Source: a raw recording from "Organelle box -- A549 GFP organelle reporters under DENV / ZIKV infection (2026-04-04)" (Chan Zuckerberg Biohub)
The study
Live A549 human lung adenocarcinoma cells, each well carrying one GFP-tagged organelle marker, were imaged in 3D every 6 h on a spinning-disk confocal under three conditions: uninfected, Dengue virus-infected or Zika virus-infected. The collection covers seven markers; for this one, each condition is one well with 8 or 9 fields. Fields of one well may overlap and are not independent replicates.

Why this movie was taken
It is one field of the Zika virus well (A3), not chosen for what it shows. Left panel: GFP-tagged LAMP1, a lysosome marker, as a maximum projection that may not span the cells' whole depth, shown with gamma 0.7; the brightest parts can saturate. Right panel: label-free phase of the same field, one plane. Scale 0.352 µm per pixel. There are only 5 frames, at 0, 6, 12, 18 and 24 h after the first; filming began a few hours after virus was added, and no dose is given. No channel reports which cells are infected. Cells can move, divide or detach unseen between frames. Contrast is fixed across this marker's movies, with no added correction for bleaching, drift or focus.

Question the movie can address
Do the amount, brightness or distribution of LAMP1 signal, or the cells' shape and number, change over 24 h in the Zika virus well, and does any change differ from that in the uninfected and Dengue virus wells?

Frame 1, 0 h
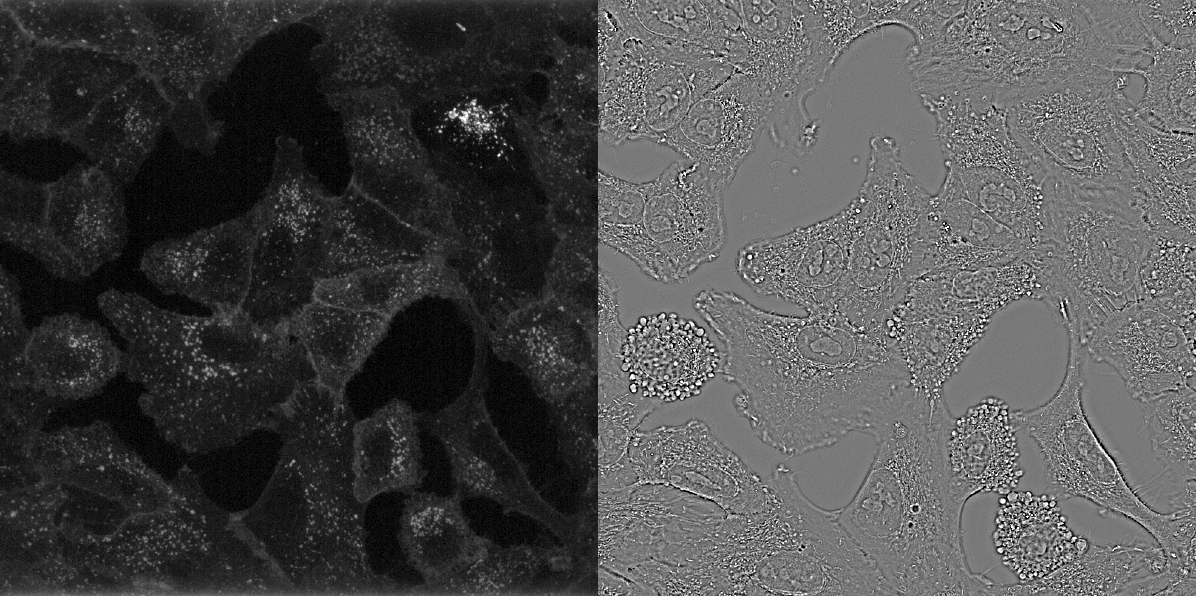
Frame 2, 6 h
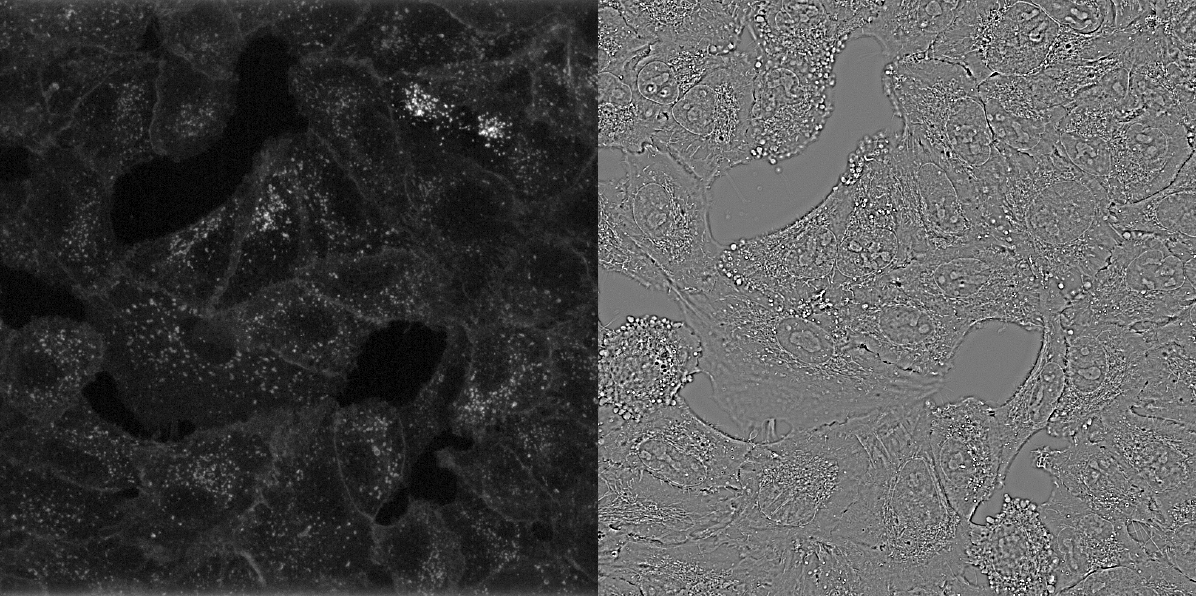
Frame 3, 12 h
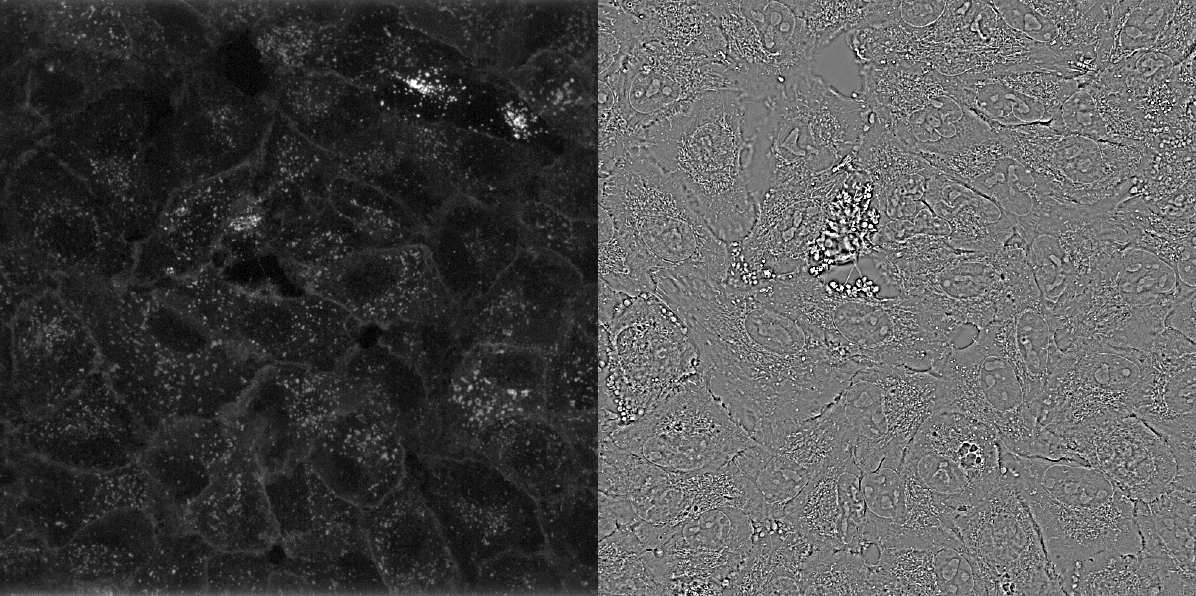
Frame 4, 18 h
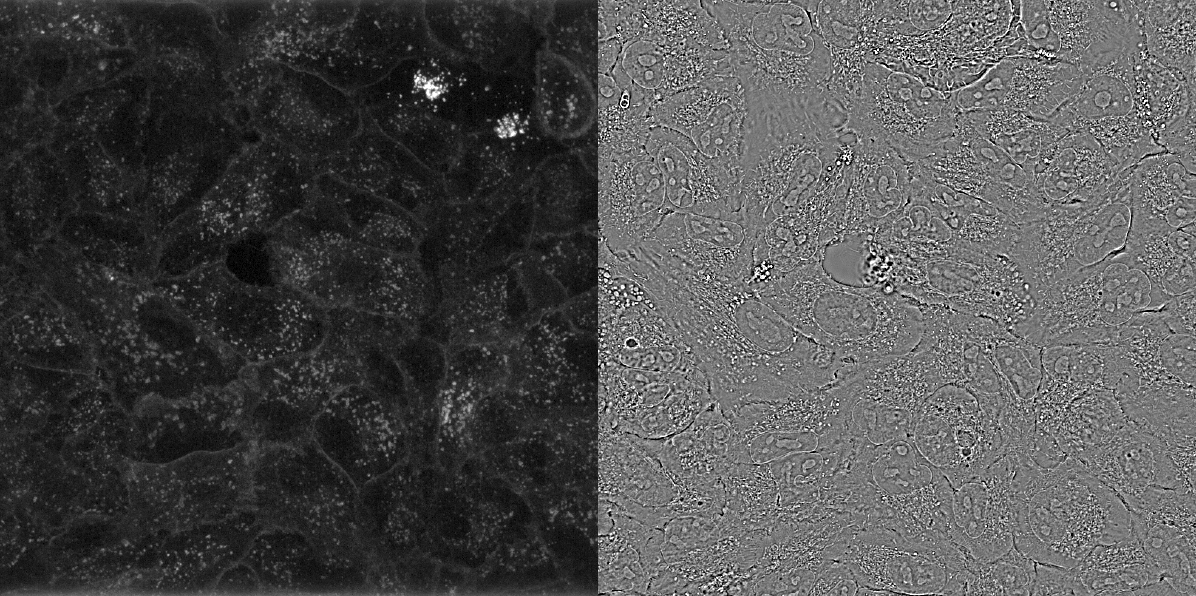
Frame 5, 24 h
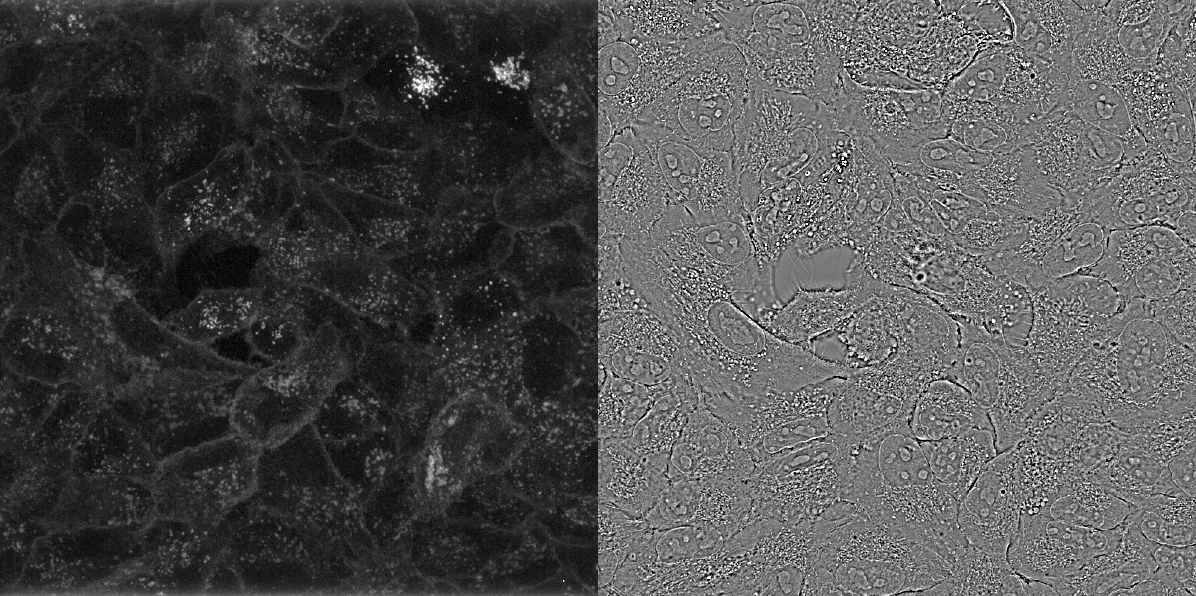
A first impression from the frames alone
Cells with the brightest lysosomes have the darkest bodies and almost no LAMP1 outline. Seen: these lysosomes far outshine all others, while the surrounding cell body is darker than its neighbours and lacks their outline and haze. The pattern persists in both presumed daughters. Inference: higher reporter expression should brighten all pools, so the cell may sort LAMP1 unusually completely to lysosomes, retrieve it quickly from the surface, or contain autofluorescent storage material with little reporter. Inheritance by both daughters suggests a stable cell state. The notes report similar cells in uninfected and Dengue fields, so virus is not needed.

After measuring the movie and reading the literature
One bright-lysosome cell family lacks surface LAMP1 glow
In one Zika-well field, a single cell with extremely bright LAMP1-GFP lysosomes and the two cells that apparently came from it had almost none of the body glow and edge outline of their neighbours, but other very bright cells, including uninfected ones, did so only sometimes.

First, what is missing: nothing here tests whether the bright puncta are GFP, whether the haze is surface LAMP1, or why the cells differ. Those need a spectrum, antibody staining and unlabelled cells, which the files do not hold.

LAMP1 largely reaches lysosomes by way of the cell surface (established). Most A549 cells here show lysosomal spots, a faint body haze and an outline, and ordinary regions with more spots tend to have more haze (Spearman 0.26-0.39).

One cell family in the upper right does the opposite. Its lysosome clusters are 6.1-11.5 times the field's median, yet in 9 of 9 readings over 24 h the signal beside them is in the lowest fifth or so of ordinary cells (21st percentile or less), and in 7 of 9 at or below the 2nd. At 24 h both nuclei are darker than 19 of 19 others, and the border between the sisters is weaker than 12 of 12 normal borders, although the weakest normal one is close. The effect is least clear at 6 h. The first reader's observation is confirmed for this family.

The state appears to be inherited: one cluster becomes two by 6 h, the summed signal is roughly shared out (366, then 238+175) and grows to 637. The division itself was not filmed.

It is not a rule. A bright cell in the same movie has the highest haze of its frame. Outside this movie, bright clusters occur in 3 of 5 movies, uninfected included, but only 10 of 21 readings have a low body signal: 3 of 4 in the Dengue cell, 5 of 11 in Zika field 8, 2 of 6 in the uninfected field. Blur and overlap make some of these unfair, but the wider claim is not shown. Bright clusters do not need virus; whether the strongly dark form occurs without it is unclear.

Could the imaging make it? The GFP picture is a maximum projection that may not span the cell, so a flat cell shows less haze and a thinner edge. That may contribute here. It does not readily explain a rounded uninfected bright cell that is dim and unlined.

I favour a rare inherited reporter variant (about 45%). Autofluorescent or ingested material in a reporter-poor cell stays at about 20%; one hollow vesicle in another field and the growing signal speak against it. A real LAMP1 sorting state is about 10%.

The nearest paper opened, PMC13193097, shows surface LAMP1 rising when sorting factors are lost. What is left as new is one family showing bright lysosomes with little surface signal, cause unknown.

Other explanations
(1) Autofluorescent storage or ingested material in a cell with little or no reporter: about 20%. For: simplest account of puncta without haze or outline; no ring was resolved in the main family. Against: growth of the summed signal after the split and ordinary phase granules. A hollow ring in a ZIKV_8 bright cell argues against it there only, and it was a single clear example.
(2) Flat cell, projection or focus: about 15%. A flat cell adds less haze and a thin edge gives a weak ridge. For: the family is spread and the phase plane shows thin lamella at 0 h; the lowest normal border (22.4) is close to the sisters'. Against: a rounded bright cell in uninfected_2 is also dim (30-34 against field 49) and unlined; nuclei of the family are darker than 19 of 19 others at 24 h.
(3) A physiological sorting or retrieval state of the same reporter: about 10%. Fits known LAMP1 routes, no direct evidence.
(4) Brighter GFP from less acidic or less degradative lysosomes: about 10%. Would not by itself remove the outline.
(5) Virus: not required for bright clusters, which also occur in the uninfected well; whether the strongly dark form occurs without virus was not shown as clearly (2 of 6 readings).

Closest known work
Nearest opened: PMC13193097 (passages): LAMP1 reaches lysosomes largely via the plasma membrane, and Arl8b or TBC1D9B loss raises surface LAMP1 in HeLa. Same: surface/lysosome balance of LAMP1 can shift. Differs: induced, population-wide, opposite direction. Left as new: one inherited bright-lysosome, low-surface family in a reporter line, cause unknown.
PMC7550188 (passages): stromal cells split into surface-LAMP1 high and low subsets. Differs: antibody, differentiation-linked, no lysosome brightness or lineage.
PMC5297682 (passages): review of LAMP sorting signals; cites Rohrer 1996 and Harter and Mellman 1992, not read. Differs: no cell-to-cell heterogeneity.
PMC11098740 (keyword passages): tagged clones differ in localization pattern and intensity. Differs: no LAMP1 passage found.
PMC8836802 (abstract only): asymmetric lysosome inheritance in neural stem cells; here both daughters keep the bright lysosomes.
PMC12393879 (abstract only): C-terminal GFP changes emerin localization; another protein.

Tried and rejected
As a general rule, "brightest lysosomes, darkest bodies" failed: tile floors of bright tiles in ZIKV_8 and uninfected_2 ranked 30-88, cluster floors were low in only 10 of 21 readings outside the main movie, ZIKV_8 nuclei (13, 19; median 27) were inside the normal range and uninfected_2 nuclei (22, 36; median 28) were not dark, and a hazy bright cell exists in ZIKV_8 (189,445) and in the main movie (454,407). Blur between dense puncta, overlap with neighbours and bright frame edges raise the floor, so these are not clean negatives. First nucleus placements were off at 12 h (17.0 became 12.5) and 0 h moved from 6.5 to 11.6 with a change in gap estimate and radius. A fixed threshold missed DENV_4's bright cell. A DENV_4 ring at (547,432) sits on a phase-dark bleb and was not counted. Nuclei and border lines were hand-placed, unblinded.

